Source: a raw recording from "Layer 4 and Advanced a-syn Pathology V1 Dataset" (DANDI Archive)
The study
Alpha-synuclein preformed fibrils, which seed Lewy-like aggregates, were injected into mouse primary visual cortex (V1), and neuronal calcium was imaged there in vivo months later. The collection follows layer 4 activity (3-6 months) and, in another mouse line, an advanced stage of pathology.

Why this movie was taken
It is one of many recordings, a spontaneous activity run in live Scnn1a-Cre:GCaMP8s mouse 1001, 6 months after injection; the file does not say whether this mouse got fibrils or was a control. Two-photon imaging of GCaMP8s, a calcium indicator targeted mainly to layer 4 excitatory neurons, which brightens when they fire and does not label aggregates. Left: fluorescence, fixed contrast. Right: same field, rise above baseline (dF/F against each pixel's 30th percentile in this clip), 0% black to +74% white, dim pixels damped; fine speckle is noise and embossed edges are tissue motion. Excerpt of raw frames 1111-1710 of 3000 at 10 Hz, 4 averaged per frame (0.4 s), 0 to 59.6 s. Frames were rigidly aligned and smoothed; bleaching was not corrected. Scale and depth not recorded; the picture may be rotated or mirrored. The clip was not chosen for its content and may be uneventful.

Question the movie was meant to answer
Without a designated visual stimulus, which cells, if any, change in fluorescence, when and where, and are any changes isolated or shared between cells?

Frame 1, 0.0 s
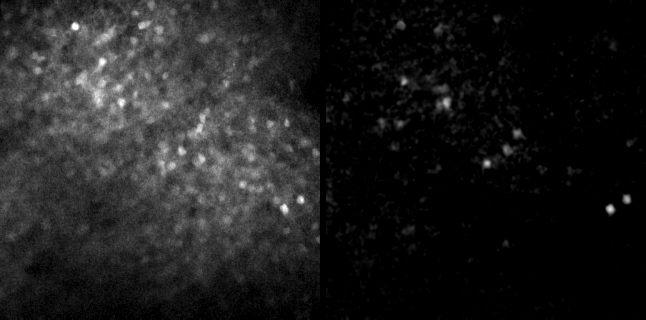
Layer 4 excitatory neurons of mouse V1 fill this plane, and the labelled cell bodies form a broad oblique band, probably where the imaging plane cuts through the layer or where expression is strongest. These cells normally take input from the visual thalamus and from one another, and pass excitation on, largely to layer 2/3. When one fires, calcium enters through voltage-gated channels and binds GCaMP8s, which brightens within tens of milliseconds and fades over some hundreds, so each 0.4 s frame sums spikes without resolving them. With no designated stimulus, the recording asks whether the neurons fire alone or together; recurrent drive, behavioural state or residual visual input could all recruit them. Alpha-synuclein aggregates could disturb that balance, but they are unlabelled and this mouse's treatment is unknown.

At the start, activity is sparse. Two neighbouring somata at one end of the band stand well above their baselines, by roughly 40 to 60%, with weaker rises in a handful of scattered cells mid-band, while most neurons stay near baseline. One of the brightest somata, at the opposite end, is raised by only about 20%, so part of its brightness probably reflects high indicator content or high resting calcium, but it is not silent. Simultaneous elevation in one frame cannot yet distinguish shared input from coincidence.

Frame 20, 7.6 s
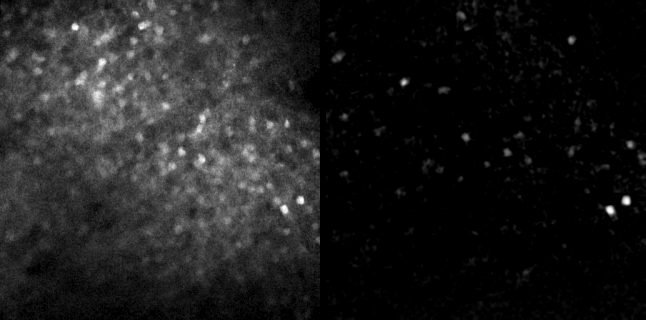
A few layer 4 neurons hold raised calcium for seconds while others rise and fall on their own schedules, so the activity so far is mostly cell by cell. The neighbouring pair at the end of the band stays elevated throughout, which outlasts a single GCaMP8s transient and suggests repeated firing, or unusually slow calcium clearance. Both strengthen by 1.2 to 1.6 s, and a third soma near them jumps from a weak to a strong rise at the same moment, so common input could have started them. They then part: one stays near its maximum until it eases at 7.6 s, while its partner sags by 3.6 s and climbs to its highest level at 7.2 to 7.6 s. Shared input does not hold them in lockstep.

Elsewhere, a far-end soma peaks at 2.4 to 3.2 s and again near 6 s, a mid-band soma builds to about 5 s and then declines, and another switches on at 6.4 s. The bright far-end soma rises weakly around 2.4 s and subsides. Faint rises across cells and the tissue between them at 4.8 to 5.2 s and 6.4 to 6.8 s have gone by 7.6 s; the tissue barely shifts, so shared neuropil activity is more likely than movement, though a small focus change would look similar.

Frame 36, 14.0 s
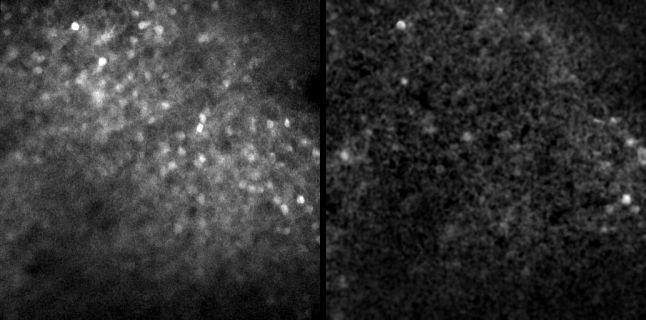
The neighbouring pair keeps diverging, which argues against a common drive setting both cells' firing. One soma dips slightly at 8.0 to 8.4 s, returns to its strongest level and holds it to 11.2 s, then loses about half its rise by 12.0 s and is only weakly elevated at 14.0 s. Its partner weakens while the first is at its strongest, reaching a low near 10.8 s, and stays moderately raised afterwards, so by 14.0 s it is the brighter of the two. Probably the first cell's repeated firing stopped and its calcium was cleared within seconds.

Elsewhere, a mid-band soma peaks at 10.8 s and fades. The bright soma at the far end of the band rises by 10.8 s and stays elevated, which shows it firing, or at least gaining calcium, on its own schedule.

A field-wide rise in somata and neuropil at 9.2 to 10.8 s vanishes by 11.6 s and returns from 13.6 s. Arousal-linked neuropil input could produce this. Ring-like and streaked edges at 14.0 s show tissue movement in that frame, but the rise had already begun at 13.6 s without it, so movement is unlikely to be its only source.

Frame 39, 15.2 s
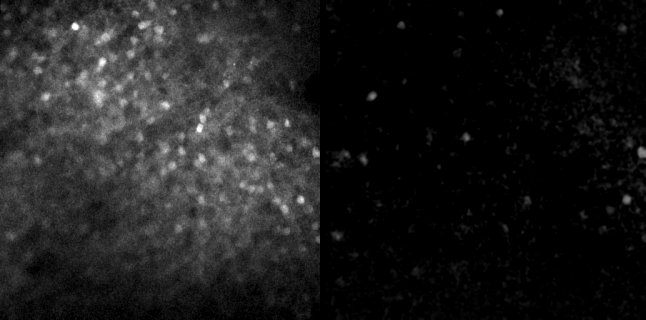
The layer 4 network drops back from its shared rise while a few neurons keep signalling on their own. The diffuse elevation across somata and the tissue between them is still at full strength at 14.4 s, weakens by 14.8 s and is almost gone by 15.2 s, leaving only a faint remnant toward the pair's end of the band. At 14.4 s the tissue has already returned to its position while the diffuse signal has not fallen, which strengthens the case for shared neuropil calcium, perhaps from a brief arousal-linked input. A change of focus depth is harder to exclude.

Individual cells follow different schedules. One soma on the flank of the band switches on between 14.4 and 14.8 s, as the diffuse signal is falling, then starts to dim, fitting a short spike burst. A soma at the edge of the field beyond the pair strengthens over the same interval and stays raised. A mid-band soma peaks around 14.4 to 14.8 s and declines. The bright soma at the far end fades, while the brighter member of the pair stays moderately elevated, so its firing probably continues at a lower rate.

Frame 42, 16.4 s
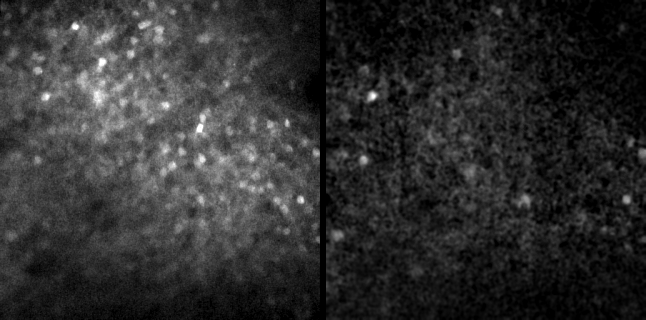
Layer 4 enters another shared rise within about a second of its quietest moment here. At 15.6 s most of the field is at baseline. By 16.0 s a faint elevation covers somata and the tissue between them, and it strengthens by 16.4 s, most clearly through mid-band rather than at the pair's end, where the last remnant lingered. It lacks the streaked edges of 14.0 s and the tissue hardly shifts, so synchronous calcium in dendrites and axons, perhaps from a shared cortical or arousal-linked input, is now more plausible, though a change of focus depth could still contribute.

Some somata add their own signal to it. The flank cell that was dimming brightens sharply at 16.4 s, probably a second burst; another flank soma and one toward the pair's end also rise. Participation is selective: the mid-band soma active at 15.2 s fades into the background and the bright far-end soma loses its rise. In the pair, the fading member falls to baseline, whereas its partner strengthens at 15.6 to 16.0 s, before most of the shared signal, and is easing by 16.4 s.

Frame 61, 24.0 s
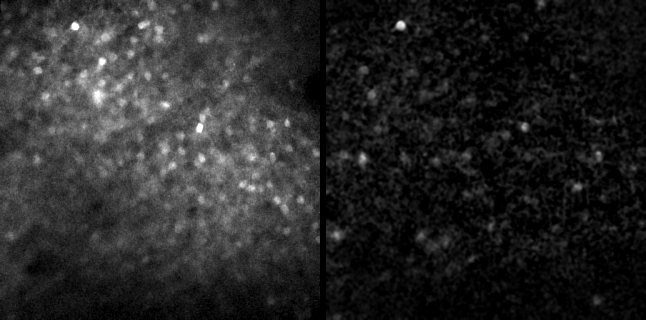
Layer 4 passes through a run of shared rises and then quietens, while the set of active neurons turns over. Calcium elevation spanning somata and neuropil at 17.2 to 18.0 s weakens by 18.8 s, surges to its strongest so far at 19.6 s and stays up, with a partial dip, through 22.0 s. It drops at 22.4 s, returns at 22.8 to 23.6 s and is fading at 24.0 s. Streaked edges reappear at 21.6 s, so movement contaminates that phase, but the surge at 19.6 s comes with almost none, which favours neuropil calcium there.

Individual cells depart from this rhythm. The flank cell that burst at 16.4 s dims over several seconds with partial recoveries, longer than one GCaMP8s transient, suggesting dwindling but renewed firing, whereas the other flank soma stays raised. Toward the pair's end, one soma is raised at 18.8 s and a close neighbour from 20.0 to 24.0 s, so proximity again does not impose a common schedule. The brightest mid-band soma remains elevated as the neuropil falls, and the bright far-end soma peaks at 21.6 to 22.0 s, dips at 22.8 s and peaks again at 24.0 s, probably two separate bursts, the second as the shared rise is already fading.

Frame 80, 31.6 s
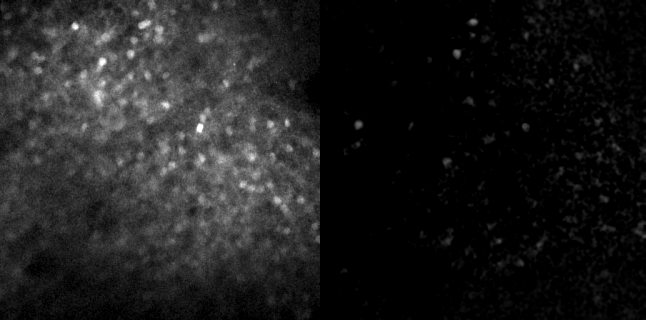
Layer 4 changes its active set again, with some neurons already firing before a shared rise and others joining at its height. The bright far-end soma stays strongly elevated through 27.2 s, apart from a dip at 24.8 s when the tissue shifts, then decays to a modest rise by 29.2 s and to almost nothing by 30.4 s. This outlasts a single transient, suggesting sustained firing that stopped. Meanwhile a flank soma switches on by 26.8 s with the diffuse signal weak and confined to the far-end half. A mid-band soma follows at 28.8 s, during a shared rise at 28.4 to 28.8 s that is strongest in neuropil toward the pair's end and its adjoining flank. Both cells peak at 30.4 to 30.8 s and are fading at 31.6 s.

At 30.0 to 30.8 s calcium rises again across somata and neuropil, now centred on the far-end half, and a soma there switches on strongly with it. The silent far-end soma again shows selective participation. The diffuse signal collapses between 30.8 and 31.2 s, yet these somata stay visible, so their activity is not just neuropil spillover. The tissue barely shifts through this collapse, so fading shared excitation is more likely than movement, although a tilted focus change could mimic the regional pattern.

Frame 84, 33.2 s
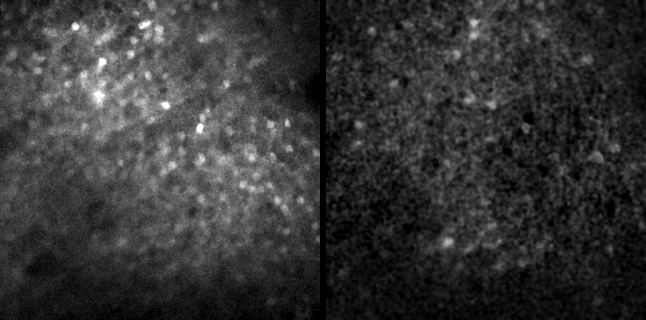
Layer 4 falls almost silent, then enters an abrupt field-wide rise. Most of the field is near baseline through 32.4 s, and the few somata left over from the previous episode follow separate courses: one at the edge of the band fades steadily, fitting calcium clearance after firing stopped, while two others hold their signal to 32.8 s, probably still firing at a low rate.

A faint elevation appears at 32.8 s and covers somata and neuropil by 33.2 s. Several somata stand above it, including one on the band's flank that was only weakly raised before. These could be recruited by a shared, perhaps arousal-linked, input. The cells keep their places, so sideways movement of the tissue cannot explain the rise. Several of the dark gaps that appear with it fall on somata whose own fluorescence stays near baseline, which suggests neurons that are not participating while the neuropil around them brightens. A change of focus depth cannot be excluded, so synchronous spiking remains unproven, but neuropil calcium is the simpler reading.

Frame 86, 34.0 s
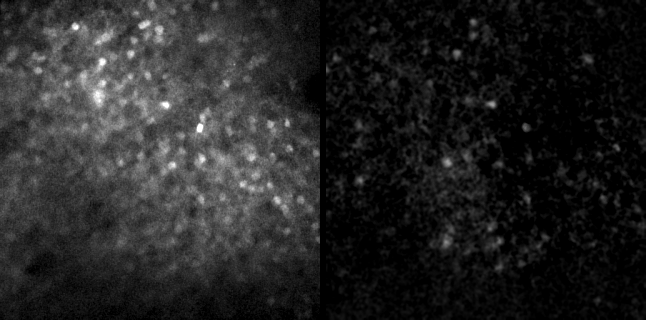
Layer 4's diffuse calcium signal falls away in less than a second, leaving a few neurons active. The elevation across somata and neuropil persists through 33.6 s and mostly collapses by 34.0 s. The dark gaps go with it, as expected if they were quiet somata visible only against brighter neuropil, and the tissue holds its position throughout, so a brief shared input to the neuropil that ends is more likely than movement. A faint patch outlasts it in neuropil on one flank of mid-band, where local dendritic and axonal calcium may linger.

Individual cells follow different courses. At the edge of this patch, the soma that had been fading since about 31 s strengthens slightly at 33.6 to 34.0 s and stands out as its surroundings dim, so it is probably still firing. One bright mid-band soma strengthens at 33.6 s and holds its rise as the neuropil falls, fitting its own firing, whereas the flank soma recruited at 33.2 s weakens. The brightest mid-band soma keeps a small rise, probably real calcium, since nothing has displaced it.

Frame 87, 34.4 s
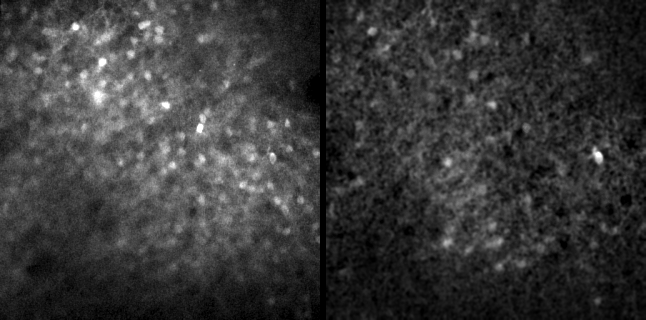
One layer 4 neuron switches on abruptly as a diffuse rise returns across the field. Its soma, barely distinct at 34.0 s in a nearly silent part of the band, roughly quadruples its rise by 34.4 s to become the strongest riser, with short processes, probably proximal dendrites, standing out beside it. Such a rapid onset fits a spike burst letting calcium into soma and dendrites. Its immediate neighbours do not match it and the tissue shifts little, so this burst is largely its own.

Somata and neuropil are elevated again, more strongly than at 33.2 s and most clearly in the flank patch, which supports lingering local calcium there. Fine processes also become visible at the far end. They could be active dendrites or axons, or processes brought into view by a slight change of focus. The soma at the patch's edge and the bright mid-band soma stay raised, while the brightest mid-band soma gains nothing from the shared rise, so participation is again selective.

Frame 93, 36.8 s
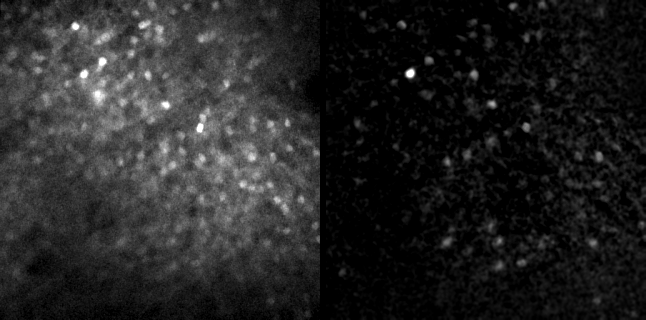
Layer 4 activity passes from one neuron to another as the shared signal fades. The cell that burst at 34.4 s holds most of its rise to 35.6 s, then roughly halves by 36.0 s and stays modestly raised at 36.8 s, slower than a single GCaMP8s transient, so its firing probably continued and then tapered off. Meanwhile a soma toward the far end starts at 35.2 s and climbs steadily to 36.8 s, probably through repeated spikes that add calcium faster than it is cleared. Its nearest bright neighbour rises only modestly, and the bright far-end soma stays low during the climb.

Diffuse rises at 34.4, 35.2 and 36.0 s accompany this hand-over, and the brightest mid-band soma gains signal at 36.0 s. The neuropil is nearly quiet by 36.8 s while the climbing soma is at its strongest, so spillover cannot explain it; common input could have helped start it, but one coincidence is weak evidence. The tissue shifts slightly from 36.0 s, too little to produce a rise this large in one cell. The flank patch has also lost most of its diffuse signal, leaving scattered active somata.

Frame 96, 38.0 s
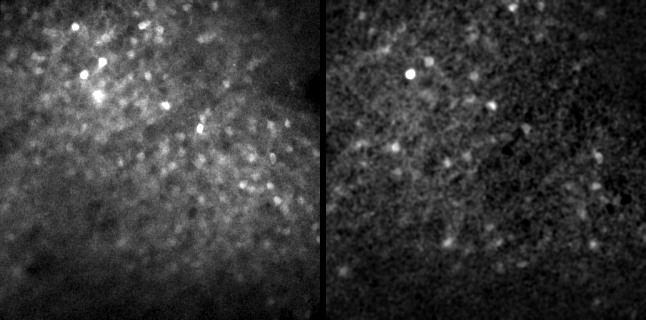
Layer 4 enters another slow, diffuse rise while its most active neuron keeps firing. The soma toward the far end that climbed to 36.8 s stays the strongest riser through 38.0 s, though past its peak. About two seconds at this level outlasts a typical single GCaMP8s transient, so repeated spiking probably renews its calcium. Its near neighbour remains only modestly raised, and a mid-band soma strengthens. The bright far-end soma shows a weak rise at 37.6 s that has gone by 38.0 s. A flank soma, only weakly raised at 37.6 s, stands out clearly by 38.0 s, probably a new burst.

The elevation across somata and neuropil starts at 37.2 s and builds to 38.0 s, strongest from the far end into the adjoining flank. The tissue shifts at 37.6 s but is back in place at 38.0 s, when the rise is larger, so sideways movement does not account for it. Regional neuropil excitation is plausible, although a tilted focus change could also produce this lopsided pattern. The flank cell's late, localised onset is better evidence of individual activity.

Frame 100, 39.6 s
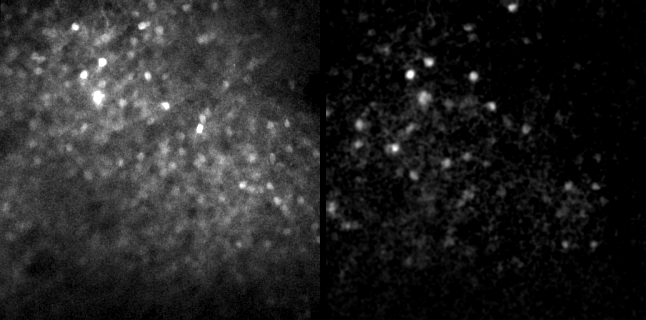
Layer 4 produces its clearest group activation so far: several neurons, mostly in the far-end half of the band, rise within about a second and outlast the diffuse signal. At 39.2 s about a quarter of some seventy active cells that can be followed exceed a 30% rise, more than their individual schedules would bring together by chance. At 38.4 s the near neighbour of the sustained far-end cell jumps from a modest rise to a strong one, and several flank somata brighten with it. Embossed edges and dark gaps show movement at that moment, so it may exaggerate the onset. Yet the neuropil elevation fades through 39.2 s and has largely collapsed by 39.6 s, while these cells stay raised after the edges have gone, which favours real spiking, perhaps triggered by a shared, arousal-linked input.

Timing and participation still differ. Another soma nearby strengthens until 39.2 s, and a broad bright body, possibly overlapping somata, emerges gradually as the neuropil falls, so spillover cannot explain it. The flank cell that began at 38.0 s reaches a strong rise by 38.4 s and holds it to 39.6 s. The bright far-end soma remains near baseline, so recruitment is selective rather than network-wide.

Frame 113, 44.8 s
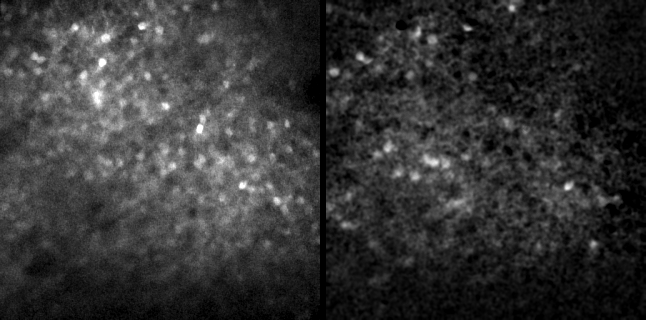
Layer 4's group activation breaks up into individual time courses, then activity shifts to a cluster on the flank. By 40.4 s the neuropil is silent, but most of the recruited somata keep a reduced rise, which supports real spiking rather than spillover. The broad bright body then loses about half its signal by 41.2 s, whereas two neighbouring far-end somata stay raised until 44.0 s and weaken by 44.8 s, so their firing probably continued for several seconds. A mid-band soma strengthens at 42.4 to 43.2 s, another at the far-end margin stands out at 43.2 s, and one toward the pair's end is raised from 42.8 s. The bright far-end soma goes the other way, sinking below its usual level from 41.2 s and further by 44.8 s. Its resting calcium may have dropped, or the cell may be leaving the focal plane.

Diffuse signal returns by 41.2 s and persists to varying degrees. Several neighbouring flank somata, some faint at 44.0 s, brighten together at 44.8 s, consistent with local shared excitation. But crescents and dark gaps at the far end show movement then, so focus change may exaggerate this; persistence after the tissue settles would favour spiking.

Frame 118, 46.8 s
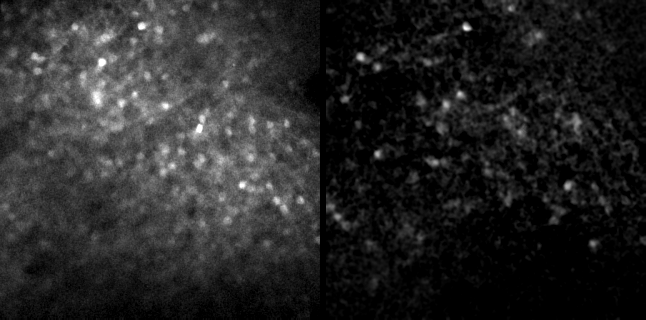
Layer 4's flank activation narrows to a few neurons while a shared rise peaks and collapses. Two adjoining flank somata strengthen at 45.2 s and keep a reduced rise at 46.8 s, after most movement edges have gone, which favours real spiking. Several of their neighbours fade by 45.6 s, so focus change or only brief firing could explain those. One soma between this cluster and the far end switches on at 45.2 s and dims over the next second, fitting a short burst.

Diffuse signal across somata and neuropil builds to 46.0 s, mostly through mid-band, and is nearly gone by 46.8 s. Streaks beside the brightest mid-band soma accompany its peak, so movement contributes. Yet one soma at the far-end margin brightens sharply at 46.0 s and outlasts the neuropil. Another, between it and mid-band, appears at 46.0 s and persists, while its neighbour becomes distinct only at 46.8 s, as the neuropil quietens. That late onset suggests individual firing rather than spillover.

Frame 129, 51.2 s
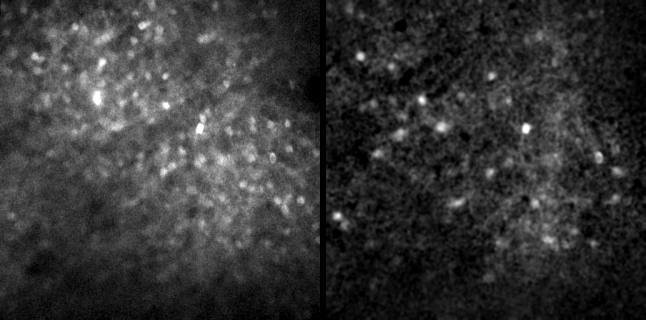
Layer 4 falls to its quietest state in the clip so far, then a new set of neurons fires as a shared rise rebuilds. By 48.4 to 48.8 s the neuropil and most somata are at or below baseline, yet the soma that became distinct only at 46.8 s stays raised, strengthens again at 49.2 s and fades mainly after 50.0 s. Its signal through the silence supports individual, probably repeated, firing.

The original pair then brightens together at 49.2 to 49.6 s and both members fade by 50.4 s, so these neighbours can share a brief activation, though the tissue shifts somewhat here. Another soma in that half follows the same course, fitting a brief burst. By 50.4 s the brightest mid-band soma, several far-end somata, including the broad bright body last active near 39.6 s, and a flank cell have risen. Most stay elevated at 51.2 s, and the mid-band soma strengthens, so this is probably sustained spiking within a partly shared activation.

The diffuse rise is strongest toward the pair's end at 51.2 s, a moment when the tissue is nearly in place. Common, perhaps arousal-linked, input is a plausible cause; ring-like somata leave a focus change possible too.

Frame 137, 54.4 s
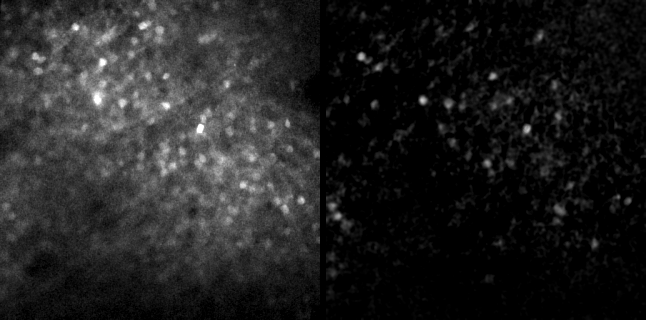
Layer 4's partly shared activation reaches its height and winds down, and a few neurons fire on their own as it fades. At 51.6 to 52.0 s as many somata are active together as in the group event near 39 s, spread over both halves of the band, but the tissue moves at the same time, so some of these rises may be exaggerated. The diffuse signal peaks at 51.6 s toward the pair's end, drops at 52.4 s, recovers at 52.8 and 53.6 s and is nearly gone by 54.4 s. The brightest mid-band soma holds its strong rise through the dip and weakens only from 54.0 s, so its sustained spiking probably tapered off independently of the neuropil.

Other cells turn over around it. One member of the original pair is active again from 52.4 to 54.0 s without its neighbour, and a soma at the field edge beyond it is bright mainly at 52.4 to 52.8 s, fitting a short burst. The broad bright body in the far-end half weakens, then strengthens again at 54.0 s as the shared signal fades, and a nearby soma becomes distinct at 54.4 s; spillover cannot easily explain either.

A ring-like soma toward the pair's end vanishes beside a dark gap at 52.4 s, again showing movement.

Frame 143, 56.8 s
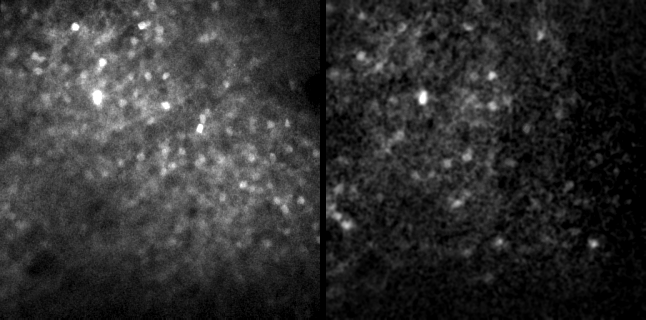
Layer 4 nearly falls silent at 54.8 s, then the broad bright body in the far-end half leads a new rise with its strongest firing so far. Its signal climbs from 55.2 s, while the diffuse signal is still weak, and keeps growing to 56.8 s, so repeated spikes are probably accumulating calcium faster than it is cleared, and spillover cannot explain it. The rising area also lengthens, suggesting that an abutting soma or a thick proximal dendrite has joined.

Others follow their own courses. The brightest mid-band soma decays to roughly half its earlier rise. A flank soma near the pair's end builds to a peak around 56.4 s, and an elongated flank body appears by 55.6 s and stays raised. Several small far-end neighbours light up together at 55.6 to 56.0 s, then fade, fitting brief local co-activation.

Diffuse signal rebuilds at 56.4 to 56.8 s, mainly in the far-end half, without strong movement edges. Regional neuropil input is plausible, though a tilted focus shift could also produce that lopsidedness.

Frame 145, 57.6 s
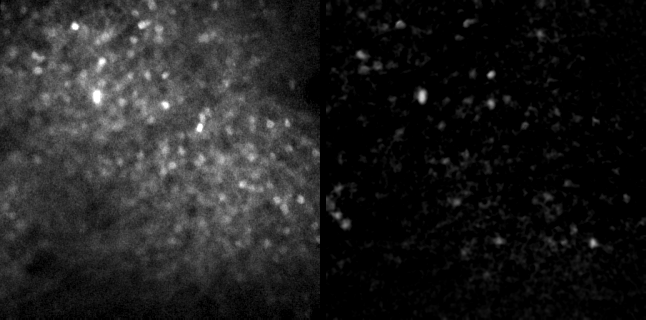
Layer 4's shared rise collapses within 0.8 s, but a small set of neurons keeps its calcium raised. The broad bright body remains the strongest riser, although it has begun to weaken by 57.6 s, so its firing is probably easing after the long build-up. Two somata between it and mid-band, one at the far-end margin and others on both flanks also stand out against nearly dark neuropil, which rules out spillover as their main source. These cells probably kept spiking, or are still clearing calcium from recent spikes.

Participation narrows elsewhere: two mid-band somata raised through 57.2 s nearly merge with the background by 57.6 s, and the elongated flank body fades, fitting the end of brief firing.

The diffuse signal drains first from the pair's end, which is at baseline by 57.2 s, and from the far-end half by 57.6 s, when both are equally quiet. The tissue is displaced at 57.6 s while the neuropil is dark, which shows that a sideways shift does not by itself raise the diffuse signal.

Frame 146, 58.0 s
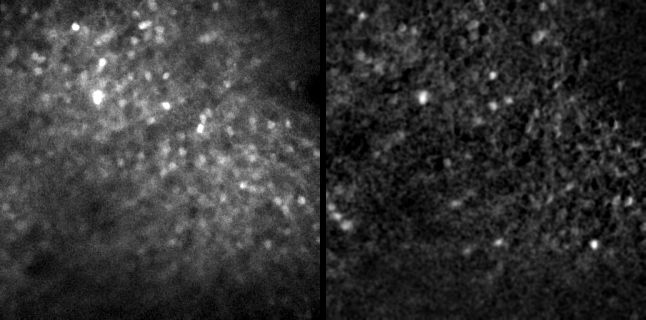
Layer 4's diffuse signal returns within 0.4 s while the tissue is moving. The rise covers somata and neuropil almost evenly, and dark gaps and crescents appear beside cells, most densely in the pair's-end half. The brightest mid-band soma contributes only a thin streak, as expected if it shifted rather than fired. Yet the tissue was displaced about as much at 57.6 s, when the neuropil was quiet, so a sideways shift alone is a poor explanation for the brightening. An arousal-linked calcium rise accompanying body movement would fit both signals, though a simultaneous change of focus depth would as well.

The already active neurons largely keep their calcium through the change. The broad bright body stays strongly raised, as do the two somata between it and mid-band and a flank soma near the pair's end. They were distinct against quiet neuropil at 57.6 s, so their signal probably reflects continuing or recent spiking. Beside those two, a faint neighbour becomes clear, perhaps a new burst. Several far-end somata instead merge with the background. Both changes could be refocusing, so recruitment remains uncertain.

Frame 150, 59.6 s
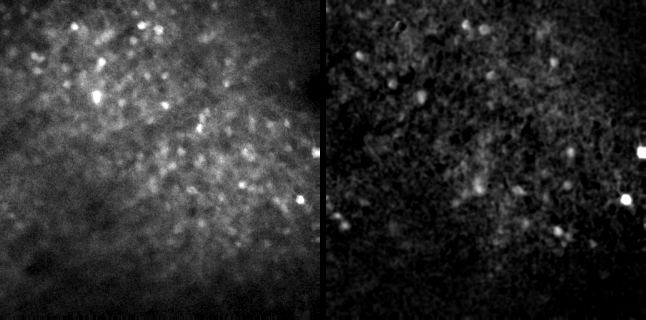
Layer 4's shared rise gives way to strong, individual firing at the pair's end. Diffuse calcium peaks at 58.4 s and persists through 58.8 s, with the tissue still displaced, so neuropil activity and focus change cannot be cleanly separated here. A soma toward the pair's end jumps with it, then fades, fitting a brief burst.

As the diffuse signal falls, two somata become the strongest risers. One is a member of the original pair, which climbs from 58.8 to 59.6 s, probably through repeated spikes, while its old partner stays at baseline. The other is the soma at the field edge, active briefly around 52.4 s, which appears abruptly at 59.2 s; lateral movement could have helped bring it into view. Spillover cannot explain signals that grow while neuropil fades.

The broad bright body holds its rise to 59.2 s and drops by 59.6 s, consistent with waning firing, while a far-end margin soma peaks at 58.8 to 59.2 s and its neighbour follows. Several mid-band and flank somata become distinct at 59.6 s, but renewed dark gaps leave these onsets uncertain. The clip ends with selective, changing participation, its shared component still partly entangled with movement.

